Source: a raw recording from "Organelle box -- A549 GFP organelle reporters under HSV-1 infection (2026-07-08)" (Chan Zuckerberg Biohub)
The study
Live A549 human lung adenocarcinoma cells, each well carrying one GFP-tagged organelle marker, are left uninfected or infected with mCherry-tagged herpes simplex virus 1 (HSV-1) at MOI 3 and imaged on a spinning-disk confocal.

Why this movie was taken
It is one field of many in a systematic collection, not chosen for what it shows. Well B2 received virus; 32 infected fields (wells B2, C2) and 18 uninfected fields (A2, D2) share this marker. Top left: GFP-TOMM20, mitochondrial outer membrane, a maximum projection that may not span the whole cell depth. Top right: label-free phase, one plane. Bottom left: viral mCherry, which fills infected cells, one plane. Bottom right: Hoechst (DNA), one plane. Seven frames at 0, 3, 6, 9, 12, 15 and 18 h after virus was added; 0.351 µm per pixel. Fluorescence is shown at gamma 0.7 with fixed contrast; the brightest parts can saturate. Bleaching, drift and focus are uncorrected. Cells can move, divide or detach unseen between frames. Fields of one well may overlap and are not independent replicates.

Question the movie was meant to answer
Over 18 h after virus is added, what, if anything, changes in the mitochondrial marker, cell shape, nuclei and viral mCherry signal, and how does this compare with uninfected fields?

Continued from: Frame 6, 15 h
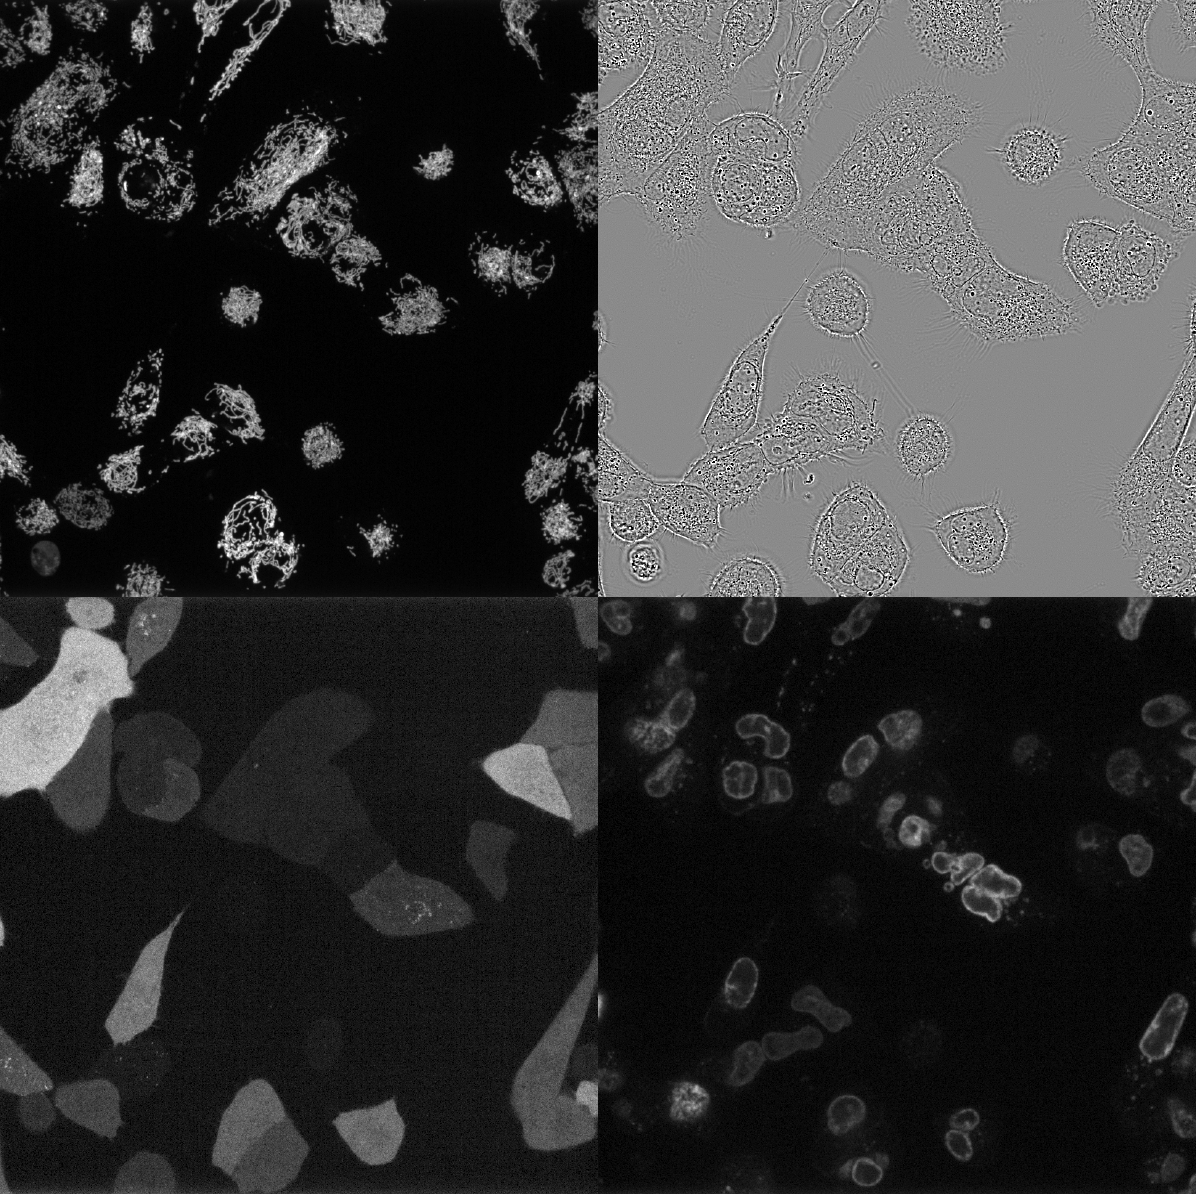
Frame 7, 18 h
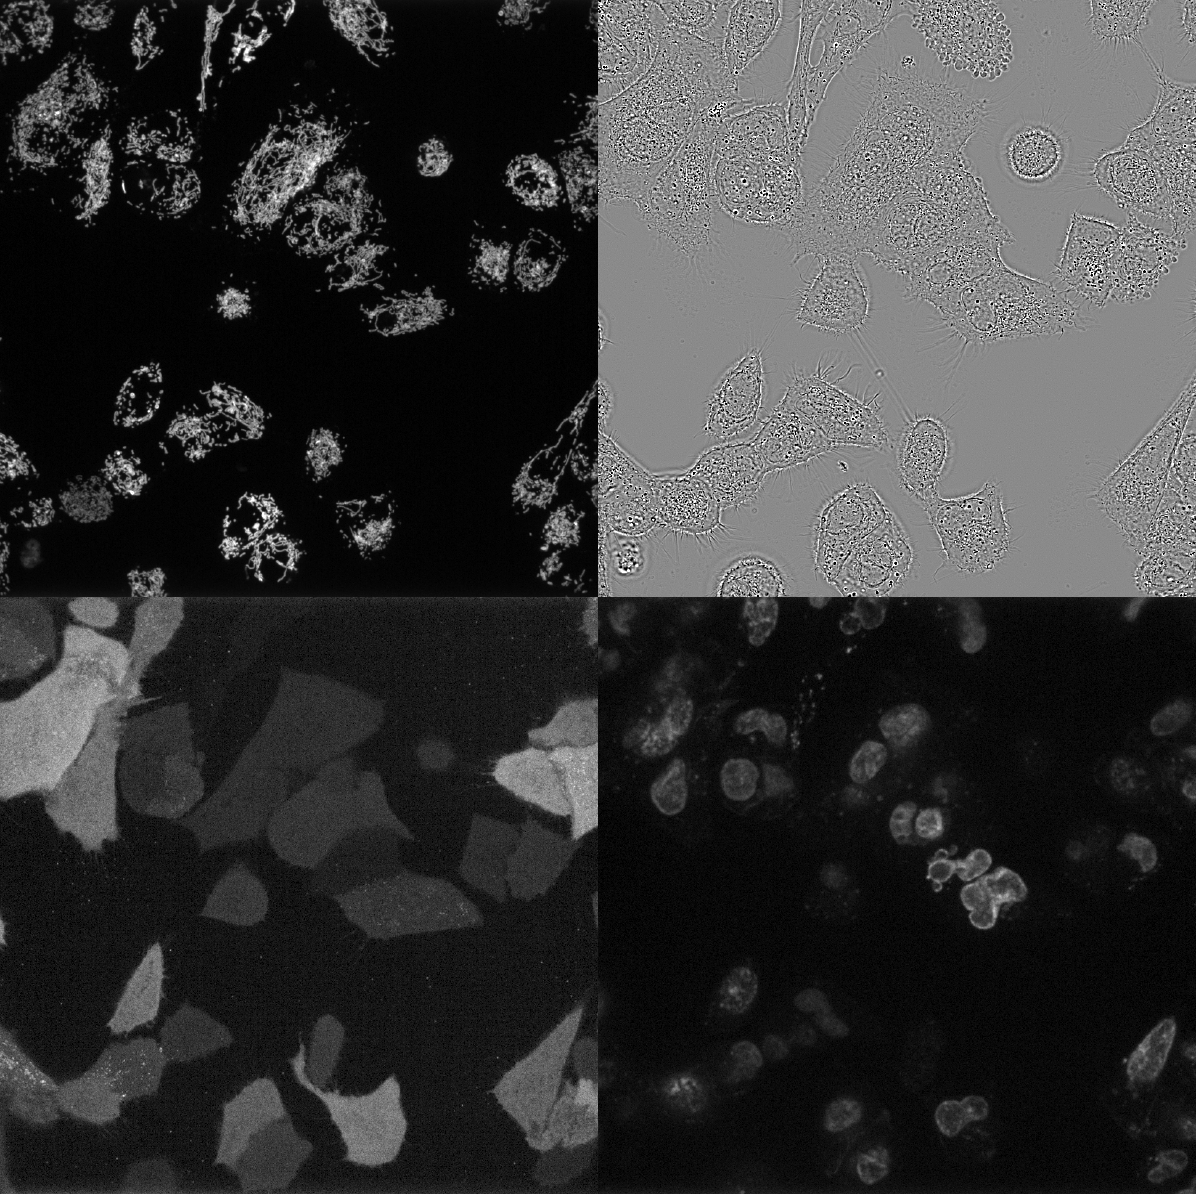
Viral expression has now reached most cells that can be followed, including late ones. The compact cell beside the central chain and the isolated sphere, both without clear mCherry at 15 h, are now positive. At least two cells still sit at background: the blebbed, granular cell at the upper edge and the outermost cell of the lower island. A plane nearer the cell base could add to the signal, because mCherry now outlines fine edge fibres while nuclear rims have blurred. Rimmed nuclei fall from about two-thirds to one in seven, but another field of this well loses its rims at 15 h and regains them at 18 h, so the loss is probably focus rather than chromatin recovering.

Infected cells still change shape in both directions. The compact cell has respread into a teardrop, and a bright lower cell has sent a process around its neighbour, while the spindle has lost its long tail and the isolated cell has become a smooth sphere. Cells cover only about 59% of the field, against 90–96% in three uninfected fields that began at 54–77%. mCherry puncta are now scattered in the chain's end cell and are prominent in a lower-left cell.

Mitochondria in the bottom pair have changed from long tubules to thick clumps and short pieces, and the spindle's form beads around its nucleus. The largest chain cell remains largely tubular. Across the field, free ends reach about 11 per 35 µm, up from 7.4 at 9 h; two other infected fields make the same rise, whereas uninfected fields stay near 9–10, so late fragmentation is probably linked to infection.

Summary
HSV-1 uses the nucleus to express and replicate its genome, so viral protein, chromatin and cell architecture can change on separate schedules. At 0–3 h, A549 cells formed spread islands, with TOMM20 in tubules and rods. At 6 h, cells beside the gap pulled in their edges, leaving fibres, while mitochondria lengthened; by 9 h several cells had rounded. mCherry was first detectable at 9 h in a few cells, reached about ten by 12 h and most traceable cells by 18 h, at very unequal levels; at least two cells stayed at background. Staggered infection or different host states could explain that spread. A faint chromatin rim began in one infected cell at 12 h, and at 15 h about two-thirds of measurable nuclei had a peripheral Hoechst rim around a dim centre, consistent with replication compartments displacing chromatin (PMC6832731). Rims looked weaker at 18 h, probably because the plane moved. Mitochondria became short pieces, clumps or beads in some infected cells by 12–18 h, yet other positive cells kept tubules. Cells rounded, respread and sent out processes, so death was not the general outcome.

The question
With three uninfected fields for comparison, the main answers are clear. mCherry rises only in infected fields. Cell cover falls here from about 78% to 59%, mostly between 6 and 12 h, and also falls in two other infected fields; uninfected fields fill in from 54–77% to 90–96%, with divisions visible. Retraction begins before detectable mCherry, so it marks virus exposure or infection below detection rather than reporter level. Rimmed nuclei reach 64% at 15 h, against 13–29% uninfected. Mitochondrial change is real but uneven: the spindle-shaped cell and bottom pair show fragmentation best, whereas the largest central cell stays mostly tubular. Hoechst dims, and lobed nuclei with small DNA bodies occur, in uninfected fields too, so neither is specific to virus. Wells are few, starting densities differ, three-hour intervals make some identities uncertain, and single planes confound nuclear and mCherry brightness.

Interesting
1. The spindle below the gap was a sphere at 9 h, but a cell there had respread by 15 h and extended a process at 18 h while strongly mCherry-positive. Early rounding may be reversible rather than terminal. Confidence is moderate; imaging every 5–10 minutes with an actin or adhesion marker would test this and exclude division.

2. A triangular, mCherry-negative cell with two facing DNA masses at 9 h was replaced by two compact cells at 12 h, joined by a thin strand that carried a bead at 15–18 h. They are probably sisters that divided after virus was added and kept a midbody; both expressed mCherry late and faintly. Confidence in the link is high, in sisterhood moderate, and low that division delayed expression. Lineage tracking with tubulin and midbody markers would decide.

3. Mitochondria seem to change twice: free ends fell from 9.3 to about 7.5 per 35 µm of network at 6–9 h, then rose to 11 at 18 h. All three infected fields did this and no uninfected field did. Other work reports elongation in infected U2OS cells (PMC9262197) but fragmentation in THP-1 cells (PMC8609356), so both may be stages. Confidence in the pattern is moderate, as rounding and overlap affect the measure; z-stacks of single tracked cells with fission and fusion reporters would test it.

